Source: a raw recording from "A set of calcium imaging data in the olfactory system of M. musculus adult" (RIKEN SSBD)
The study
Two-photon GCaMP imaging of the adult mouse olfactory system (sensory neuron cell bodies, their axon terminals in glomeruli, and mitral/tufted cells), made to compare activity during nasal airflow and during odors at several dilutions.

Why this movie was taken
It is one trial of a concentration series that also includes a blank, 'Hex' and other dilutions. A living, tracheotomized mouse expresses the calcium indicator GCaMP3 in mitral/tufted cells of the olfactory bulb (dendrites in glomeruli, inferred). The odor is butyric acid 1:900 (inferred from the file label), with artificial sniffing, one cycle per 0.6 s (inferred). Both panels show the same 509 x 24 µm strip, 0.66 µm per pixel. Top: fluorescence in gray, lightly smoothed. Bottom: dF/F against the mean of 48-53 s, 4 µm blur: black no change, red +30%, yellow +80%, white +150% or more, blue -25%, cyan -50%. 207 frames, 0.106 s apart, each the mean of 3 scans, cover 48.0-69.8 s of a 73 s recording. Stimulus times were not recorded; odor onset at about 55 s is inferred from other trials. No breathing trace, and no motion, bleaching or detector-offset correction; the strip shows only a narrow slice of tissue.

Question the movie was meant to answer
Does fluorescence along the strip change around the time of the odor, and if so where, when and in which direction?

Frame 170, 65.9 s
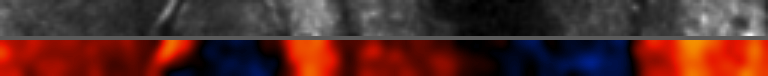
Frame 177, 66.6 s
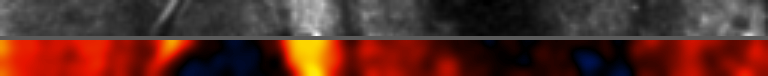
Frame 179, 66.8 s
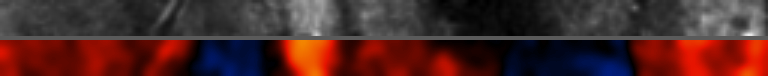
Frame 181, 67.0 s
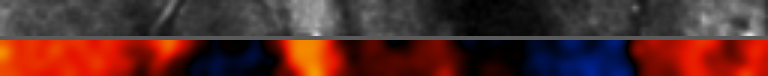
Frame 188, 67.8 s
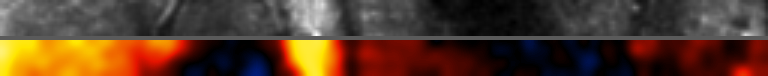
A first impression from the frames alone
The two outputs excited first fall silent during the odor, then return about 4 s after its inferred end. Seen: the far left exceeds +150% and the narrow patch reaches about +140% soon after 55 s. Both are near baseline by 60-64 s, then rise from about 65 s to roughly +90% and are still high at the end. Only the early responders do this. The earlier notes add that the blank lacks it and that at 1:300 the far left returns later and weaker. Inference: the highest-affinity sensory axons may be driven into adaptation or depolarization block and resume release as residual odor falls through their working range. The glomerulus would then report a concentration window twice, rising and falling. Post-inhibitory rebound or recovered vesicle release are rivals.

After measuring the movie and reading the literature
Smell-driven brain patches go quiet, then reactivate late
In one mouse, in both trials with butyric acid, two strongly excited patches of the smell-processing brain area went quiet while the odor was still being delivered and became active again about four seconds after it ended; the cause was not tested.

The cause is untested: no sensory-axon imaging, odor sensor, receptor block or repeat trial exists in these movies. What follows is one mouse, two butyric acid trials and three others.

Mitral and tufted cells carry the olfactory bulb's output, and each glomerulus gathers input from one receptor type. In both butyric trials, 2 of 2 chosen patches are strongly excited within 0.1-0.2 s of odor arrival, then lose their activity while odor continues. At 1:900 the narrow patch is at baseline by 58-60 s; the far left declines more slowly, to +9% by 60-61.5 s. Both are at or slightly below baseline at 62-64 s and climb from about 65 s to the end, 3.5-4.5 s after the inferred odor end. Every block of both patches shows the rise in both trials, and none does in the other movies. The image does not shift sideways and the late map matches the early one. Averaging and smoothing treat neighbours alike and could not make this, although the exact size depends on display scaling and the excerpt stops before the late peak is complete.

At 1:300 the far-left return is later and weaker. Hex drives the far left to nearly the same first peak, yet it stays active until odor end and does not return in either trial. The narrow patch shows only a small late rise after Hex. Strong excitation alone is therefore not enough.

The claim that only early responders do this is too broad: the far right also starts early without falling silent, and a neighbour rises modestly.

I first took loss of the airflow rhythm as a sign of failed input. The wider count went against that. The rhythm is lost after butyric acid in both patches, but also in two areas that never return, and in the far left after weak Hex. It looks like a general after-effect of strong excitation, and inhibition can remove it too.

I favour overdriven inputs that resume as lingering odor thins, at about even odds. The far right remains active for seconds only after butyric acid, and stronger odor delays the far-left return. But low-affinity areas switch off promptly, and one trial per dilution cannot separate concentration from chance. Inhibition inside the bulb outlasting the odor is the main rival; rebound or a weak late odor leak is not excluded.

The nearest paper opened describes sensitive glomeruli whose output falls at high concentration, attributed to bulb inhibition (PMC11908152). What is left as new is the silence during one pulse and the delayed return. The probable source paper could not be opened and may plot these traces.

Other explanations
1. Bulb inhibition (lateral or feedforward) outlasting odor, possibly sustained by the still-active far right, then release with or without residual odor: about 30%. For: far-right decline overlaps the return; inhibition removes the ripple in 118-138 during Hex; nearby literature attributes high-drive suppression to it. Against: inhibition in Hex ends within about 0.5 s of odor end; baseline fluorescence barely drops in the silent patches.
2. Rebound without residual odor: about 10%. For: narrow patch undershoots and rises 10-20% after Hex in both trials. Against: long delay, slow rise, far left 0 of 2 after Hex.
3. Second weak odor leak or valve event near 65 s: about 8%. Against: far right falls and low-affinity areas stay flat then; blank and Hex far left show nothing. No odor sensor, and a leak in the butyric line would repeat in both butyric trials, so not excluded.
4. Motion, focus or processing artefact: about 2%. Against: lateral shift 0 pixels; early and late maps correlate 0.98-0.99 (narrow) and 0.89-0.95 (far left); about 0.1% saturated pixels; no repeated frames. Averaging three scans, smoothing and fixed gamma act alike on every region and cannot make a late rise in two patches while neighbours fall. dF/F size does depend on display black point (about +0.6 versus +1.0 to +1.3), and far-left peaks are clipped in colour. The excerpt ends at 69.8 of 73 s, so the late peak and its end are unseen.

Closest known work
Nearest opened: PMC11908152 (passages read), mitral/tufted glomeruli whose output rises then falls with concentration, most in sensitive inputs, attributed to bulb inhibition. Same: sensitive glomeruli lose output at high drive. New here: silence during one odor pulse and a return seconds after it ends.
PMC7198493 (passages read): OMP-null mouse sensory neurons burst, are silenced by depolarization for seconds, then recover. Differs: mutant cells; wild type/heterozygous kept firing.
PMC6045664 (passages read): Ano2 limits axon responses to strong odor, proposed through sodium-channel inactivation. Differs: 2 s odor, no late return in passages read.
PMC8059884 (passages read): transient, adapting or prolonged glutamate input; suppression mirrors input. No silence then return in passages read.
PMC9925048 (passages read): locust offset motifs, inhibited first, immediate.
PMC4585128 (passages read): peripheral glomerular habituation, recovery over minutes.
PMC8474650 (passages read): output can adapt more than input, against a purely peripheral account.
PMC3578271 (abstract only): juxtaglomerular cells code offset.
From memory, not found by a check: depolarization block in fly-larva sensory neurons with recovery as odor falls. A lead only.

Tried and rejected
Loss of airflow ripple as a specific marker of the silenced state: rejected on the wider count. It is also lost in 60-90, in right 190-210 at 1:300 and in far left after Hex 1:8100, without a return; and single blocks are noisy (ripple under half of baseline in 12 and 15 of 27 far-left, 8 and 4 of 9 narrow blocks at 1:300 and 1:900).
A concentration clock: 1:300 versus 1:900 shifts have the predicted direction but vary from 0.1 to 1.9 s, one trial each.
Strict reverse order of glomeruli by sensitivity: only rough; the 118-138 maximum varies (64.4, 66.1 s) and late maxima are cut off.
Sniff phase during the steep decay: not interpretable.
Motion, saturation and repeated frames: checked, not the cause.

